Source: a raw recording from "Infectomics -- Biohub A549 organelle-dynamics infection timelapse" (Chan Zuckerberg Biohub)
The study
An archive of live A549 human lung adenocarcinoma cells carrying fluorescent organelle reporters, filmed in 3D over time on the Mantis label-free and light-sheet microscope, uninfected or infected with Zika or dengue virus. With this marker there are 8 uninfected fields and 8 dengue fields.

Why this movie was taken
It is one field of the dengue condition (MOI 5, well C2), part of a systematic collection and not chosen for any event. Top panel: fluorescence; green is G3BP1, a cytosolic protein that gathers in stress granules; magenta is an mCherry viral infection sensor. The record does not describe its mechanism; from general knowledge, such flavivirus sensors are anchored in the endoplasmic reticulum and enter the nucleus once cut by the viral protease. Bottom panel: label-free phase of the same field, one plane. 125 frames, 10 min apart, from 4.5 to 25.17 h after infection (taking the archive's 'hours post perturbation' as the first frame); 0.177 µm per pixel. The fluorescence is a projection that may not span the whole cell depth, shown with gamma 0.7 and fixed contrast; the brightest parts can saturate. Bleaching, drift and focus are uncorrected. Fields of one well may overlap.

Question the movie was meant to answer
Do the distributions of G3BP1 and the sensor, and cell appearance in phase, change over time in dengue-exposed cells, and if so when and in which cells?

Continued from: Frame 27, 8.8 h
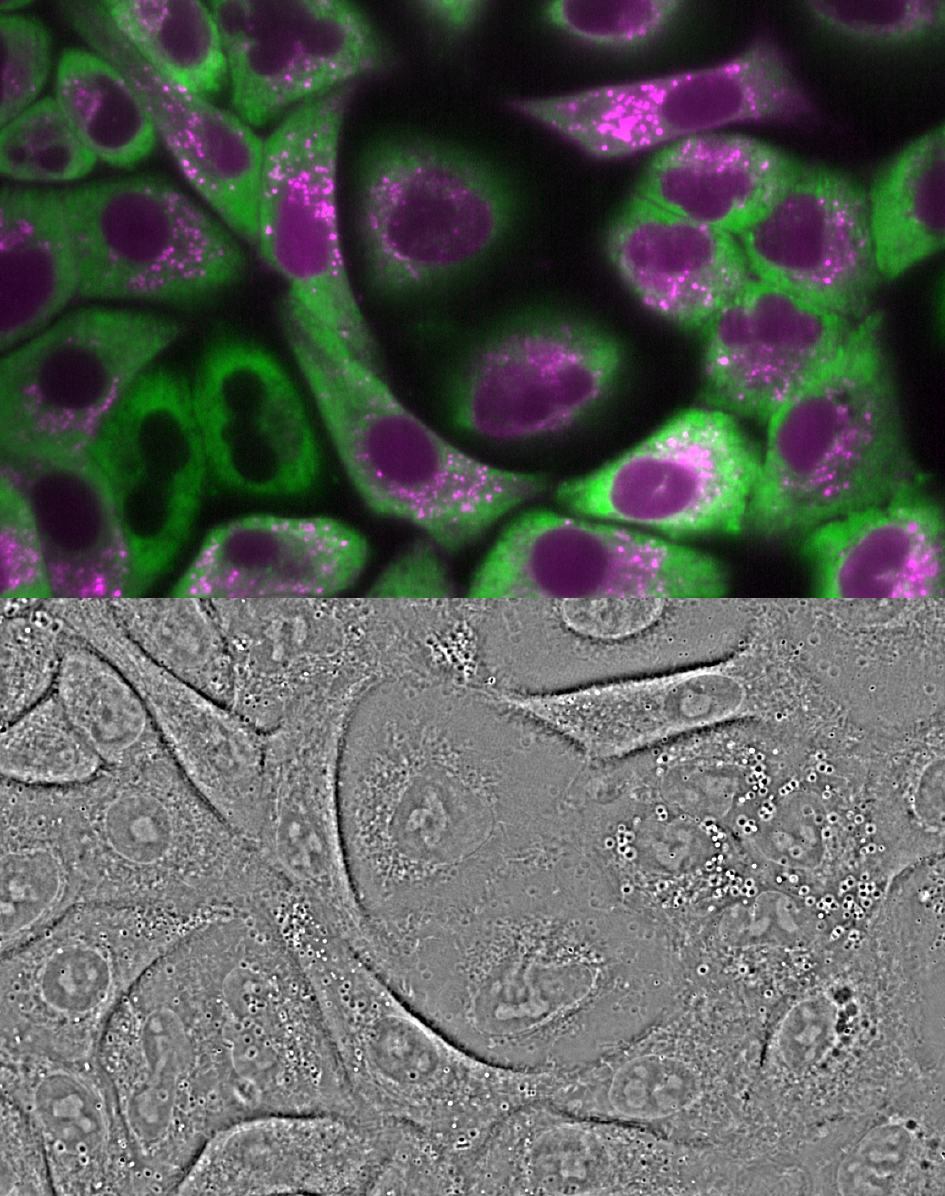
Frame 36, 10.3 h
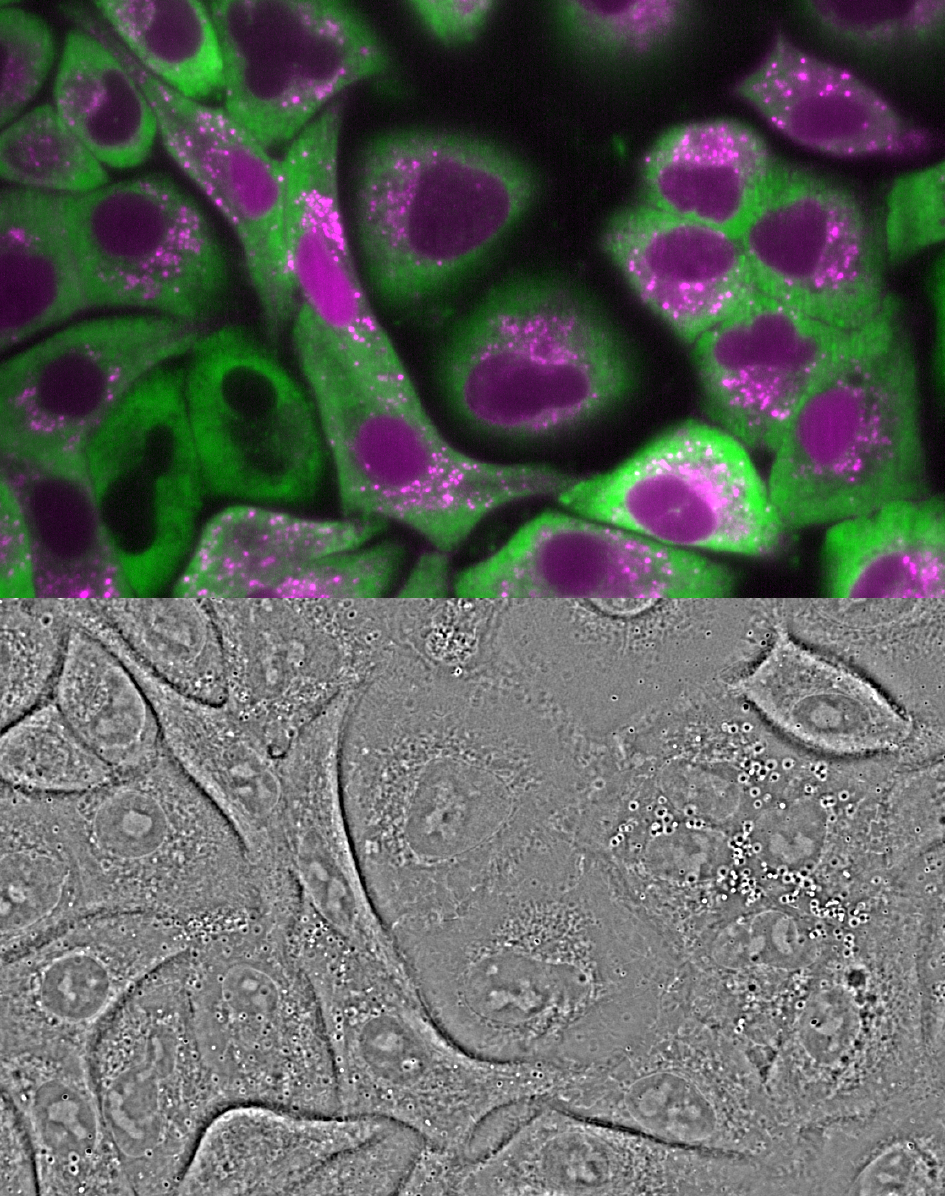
The tapered cell now gives the clearest sign so far of sensor entering a nucleus. Its nuclear sensor roughly doubles between 8.8 and 10.3 h, while puncta remain beside the nucleus. Viral protease cutting the sensor free for import would fit: in other work, an ER-anchored protease reporter began entering nuclei about 8 h after dengue infection, and not in mock-infected cells [PMC9640912]. However, this nucleus also narrows and elongates, so compression or cell thickness could add to the rise. Its nucleoli look intact, and G3BP1 stays diffuse, so entry precedes any visible stress-granule response.

Its sister, the wedge-shaped daughter, brightens in the nucleus over the same interval, and so does the vacuolated cell. Both sisters divided only a few hours ago, so rebuilding of nuclei could contribute in them, but the vacuolated cell has not divided.

The spindle-shaped cell migrates away by more than 20 µm, drawing in its rear between 9.3 and 9.8 h, then elongating again. Its sensor clumps disperse into separate puncta while its nucleus stays comparatively dim, so conspicuous clumping has not so far predicted nuclear entry.

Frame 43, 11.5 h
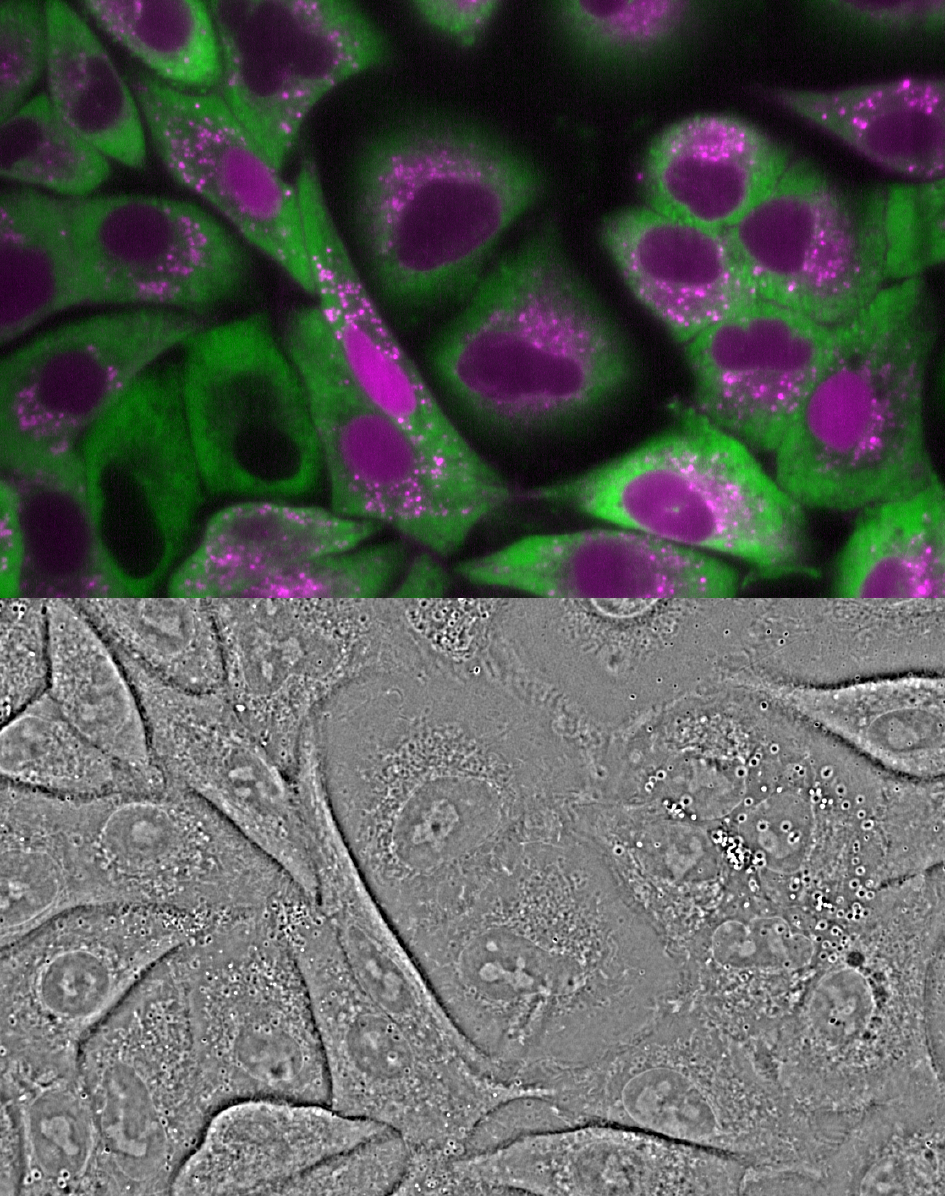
The vacuolated cell joins the tapered cell as a candidate infection. Its nuclear sensor climbs steadily, making this nucleus plainly brighter than those in the adjoining cluster by 11.5 h. Because the nucleus stays broad and rounded, squeezing explains this rise poorly; import of protease-released sensor is more likely, though leakage of soluble sensor remains possible. Its vacuoles persist at a steady size beside the nucleus. The tapered cell's nucleus stays bright as the cell slides past its neighbour and its puncta spread out, but it also stays narrow, so its shape remains a confounder. In both cells nucleoli persist and G3BP1 is diffuse, so no visible stress-granule response accompanies nuclear entry.

In the sensor-poor pair, nuclear lobes rearrange: in one cell the upper G3BP1-free area fades while the lower sharpens, probably through nuclear rotation or movement in depth. With so little sensor, these cells cannot be scored for infection.

The G3BP1-bright cell dims as it spreads, as expected if thickness contributed to its brightness.

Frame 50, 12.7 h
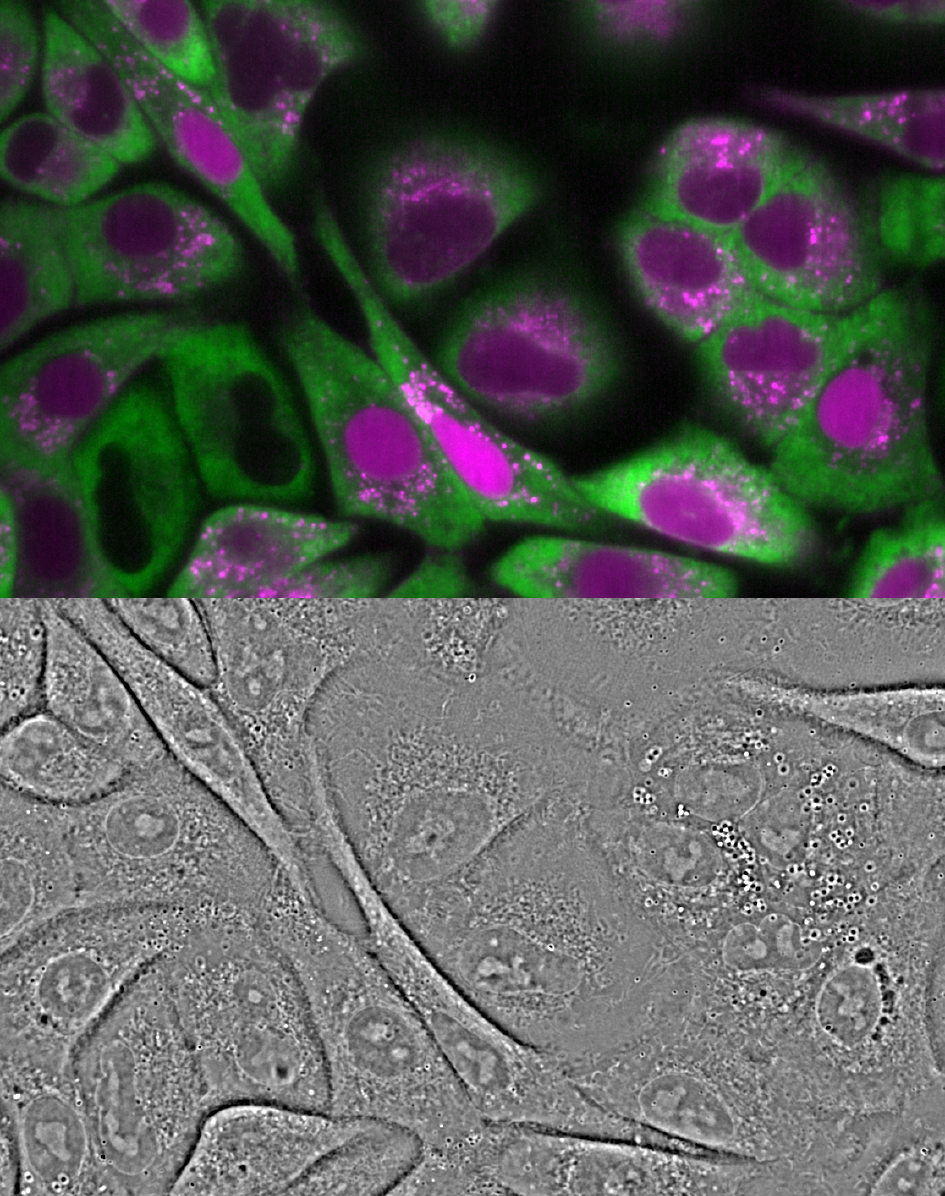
The tapered cell becomes the strongest infection candidate. Its nuclear sensor keeps climbing through 12.2 h to nearly the display limit by 12.7 h, without the nucleus narrowing further. That continued rise weakens compression as the explanation and favours import of sensor freed by viral protease. Puncta bunch behind the nucleus and brighten too, so the nuclear pool is not visibly filled at their expense; they may be a separate lysosomal or aggregated pool, with new synthesis adding sensor. Cell thickening could contribute, but G3BP1 shows no matching rise and forms no granules.

The cell also stays motile, carrying its nucleus more than one nuclear length toward the G3BP1-bright cell while its rear thins. Its wedge-shaped sister, whose nucleus is now moderately bright, draws out the opposite way and a gap opens between them. The vacuolated cell's nuclear signal also rises further, and that of the broad cell beside the tapered one begins to climb.

In the sensor-poor pair, the upper nuclear lobe reappears, so its earlier fading probably reflected movement in depth.

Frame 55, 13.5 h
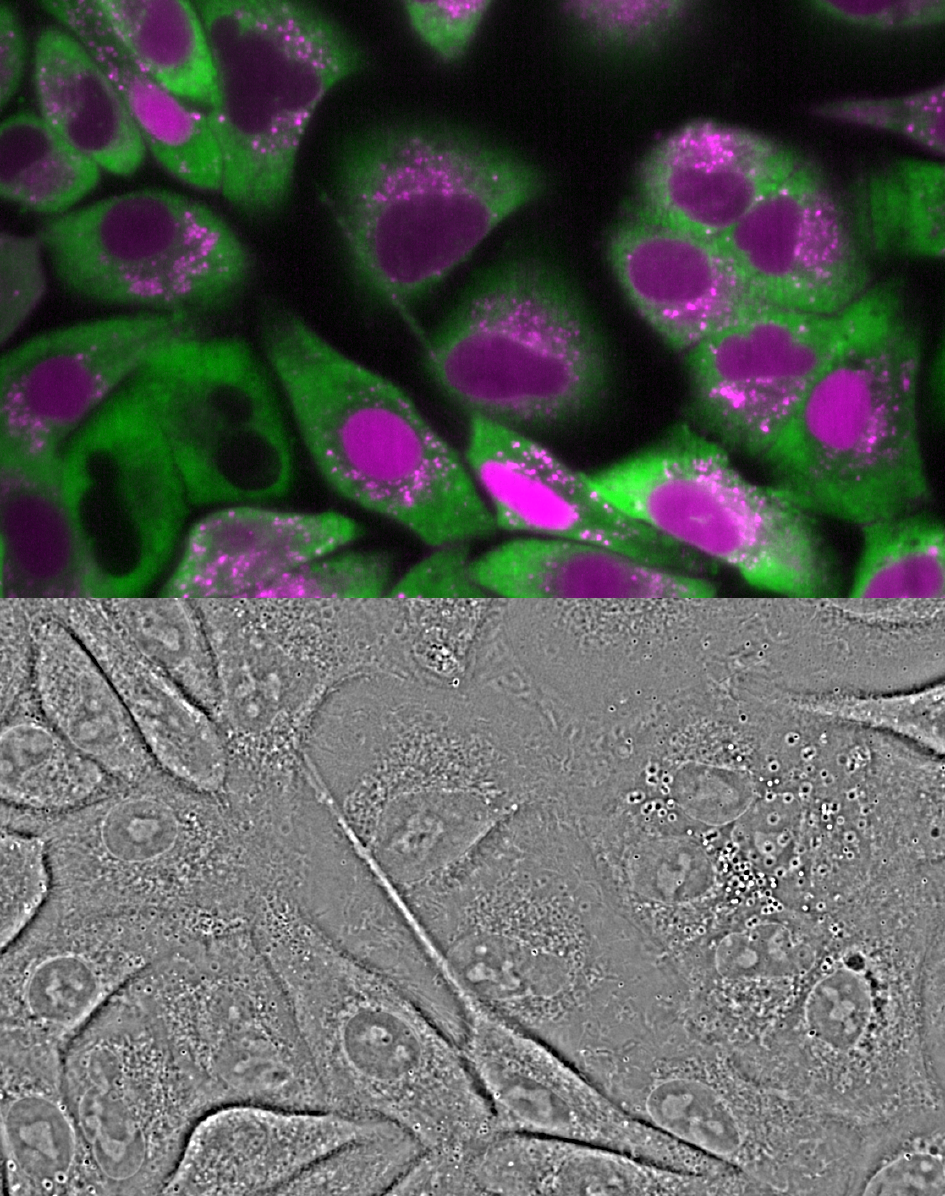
The tapered cell, still the strongest infection candidate, keeps migrating and stretches its rear into a thin, straight strand. By 13.2 h most G3BP1-containing cytoplasm has left this tail, yet its far end remains anchored at 13.5 h. Its straightness suggests tension held by surviving adhesions, unlike the spindle-shaped cell's rapid recoil. The sensor puncta bunched behind the nucleus spread around it, probably as the cell body advances, while the nuclear signal reaches display saturation at about 13.0 h. Nuclear sensor therefore does not depend on that crowding, and its accumulation has not visibly stopped movement.

Its wedge-shaped sister withdraws its long tip by 13.2 h, briefly leaving fine strands across the gap, probably retraction fibres, and becomes compact. Its nuclear signal rises too, but thickness confounds the latest part.

The broad cell to the tapered cell's left becomes a firm candidate: its nucleus stays rounded and evenly spread while its sensor roughly doubles from 11.5 to 13.3 h, nearly matching the vacuolated cell. Neither squeezing nor recent division explains that. The vacuolated cell's signal rises slightly more. G3BP1 stays diffuse in all of them.

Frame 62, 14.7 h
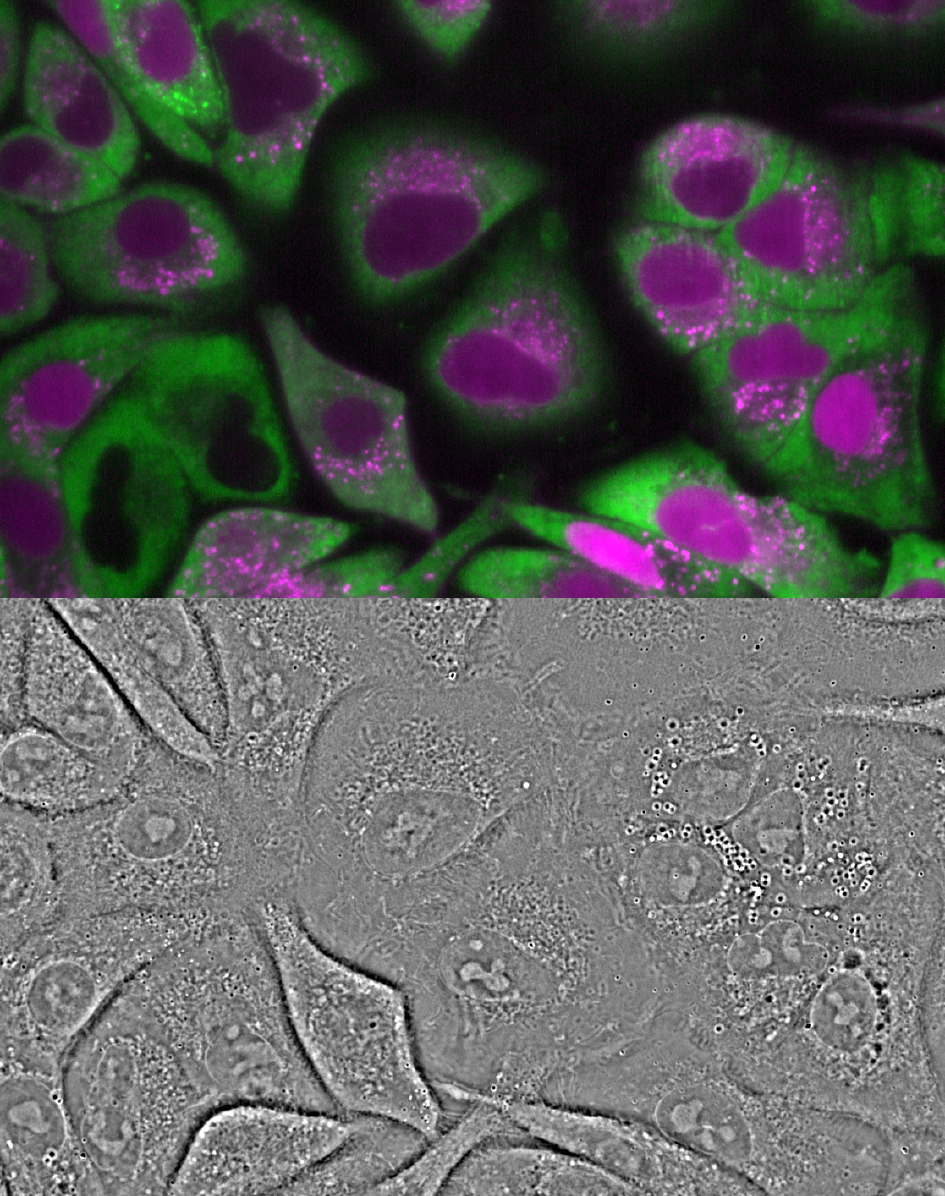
G3BP1 is probably condensing into the first convincing stress granules. In the cell at the upper-left group whose nucleus lies beside the wedge-shaped daughter, discrete G3BP1 spots appear by about 14.5 h and persist at 14.7 h, without matching sensor puncta. This fits stalled translation; its nuclear sensor is only moderate, so a link to infection is unproven, and neighbours remain diffuse.

The broad candidate cell changes abruptly between 14.5 and 14.7 h. It pulls in its edges, its nuclear border and nucleoli fade in phase, and nuclear sensor drops as sensor haze appears in the cytoplasm. Mitotic entry with nuclear envelope breakdown is likely, releasing the soluble nuclear pool and lifting the cell out of projected depth. However, G3BP1 remains partly excluded, and membrane rupture could also dim both signals. Re-formation of nuclei would decide.

The tapered cell's anchored tail releases by 13.7 h, leaving a blunt rear that narrows again by 14.7 h. Its intense nuclear sensor survives this recoil, further weakening cell stretching as the explanation.

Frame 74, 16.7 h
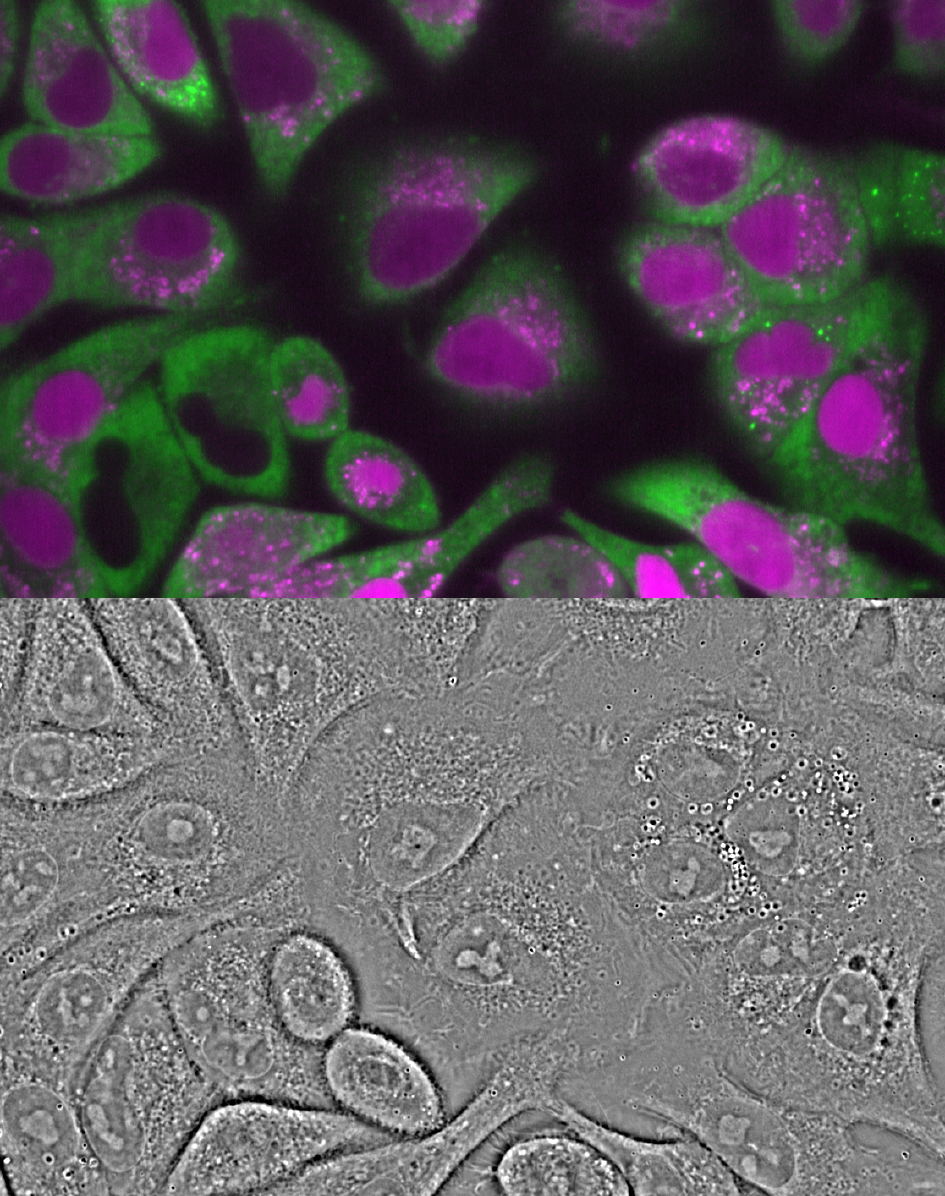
The broad candidate cell was entering mitosis, not rupturing. It rounds by 15.0 h with sensor dispersed through it, cleaves by 15.3 h, and by 15.7 h both daughters have compact nuclei that exclude G3BP1 and recapture sensor. The lower daughter inherits most of the puncta. Nuclear import of a soluble pool explains this recovery, but does not show that the viral protease released it; the nuclei's small size also concentrates signal. Unlike the earlier daughters, these remain compact ovals at 16.7 h, so re-spreading is slower. Another cell, at the lower edge left of the tapered cell, rounds by 16.7 h and loses its distinct nuclear sensor, probably entering mitosis too.

G3BP1 condensation probably spreads: a few discrete spots without matching sensor appear in the bilobed-nucleus cell by about 16.0 h and are clear in a right-edge cell by 16.5–16.7 h, while the upper-left cell keeps its bright spots. Nuclear sensor holds steady in the vacuolated and G3BP1-bright cells, since a background step at 16.5 h accounts for their apparent gain, but it creeps up in the cluster. The vacuolated cell shows few spots, so nuclear sensor and granules remain poorly matched cell by cell.

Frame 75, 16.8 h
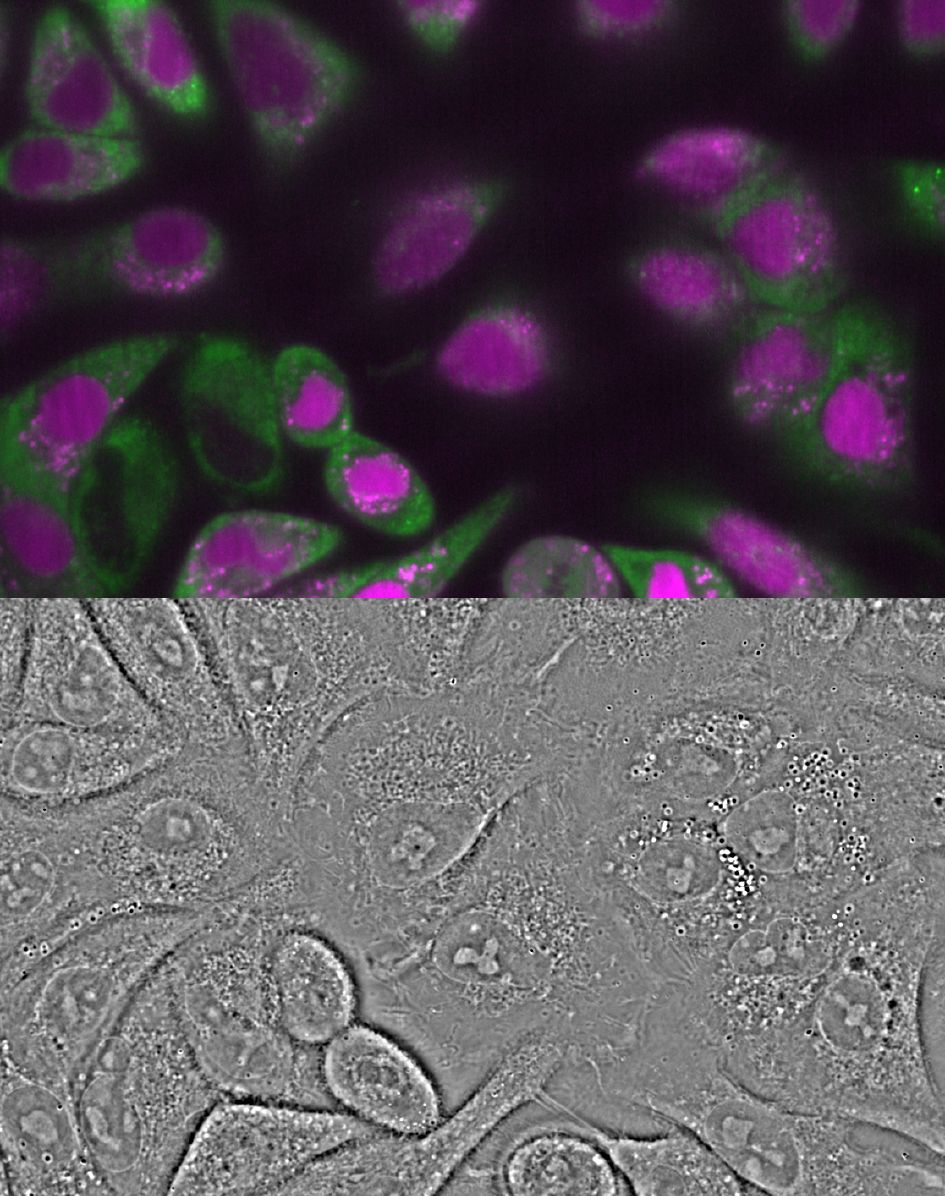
The cells probably did not change much in these 10 min. Phase shows the same spread cells, nuclei and nucleoli, while G3BP1 fades abruptly from flat cell margins across the field, so the fluorescence is probably sampling a higher, defocused layer. The compact daughters remain bright, as expected of taller cells, and cytoplasmic G3BP1 now veils the nuclei of the sensor-poor pair, probably from above.

The loss of G3BP1 spots in the bilobed-nucleus cell therefore cannot be read as stress-granule disassembly. The granules may lie in the flatter layer no longer captured; the right-edge cell still shows a few. Nor is the dimmer nuclear sensor in several cluster cells evidence of export. The vacuolated and tapered cells keep strong nuclear sensor despite the shift, so their status as candidates holds.

The rounded cell at the lower edge still mixes G3BP1 and sensor through its body around darker central patches, perhaps chromosomes. This supports mitosis, but it has not yet cleaved.

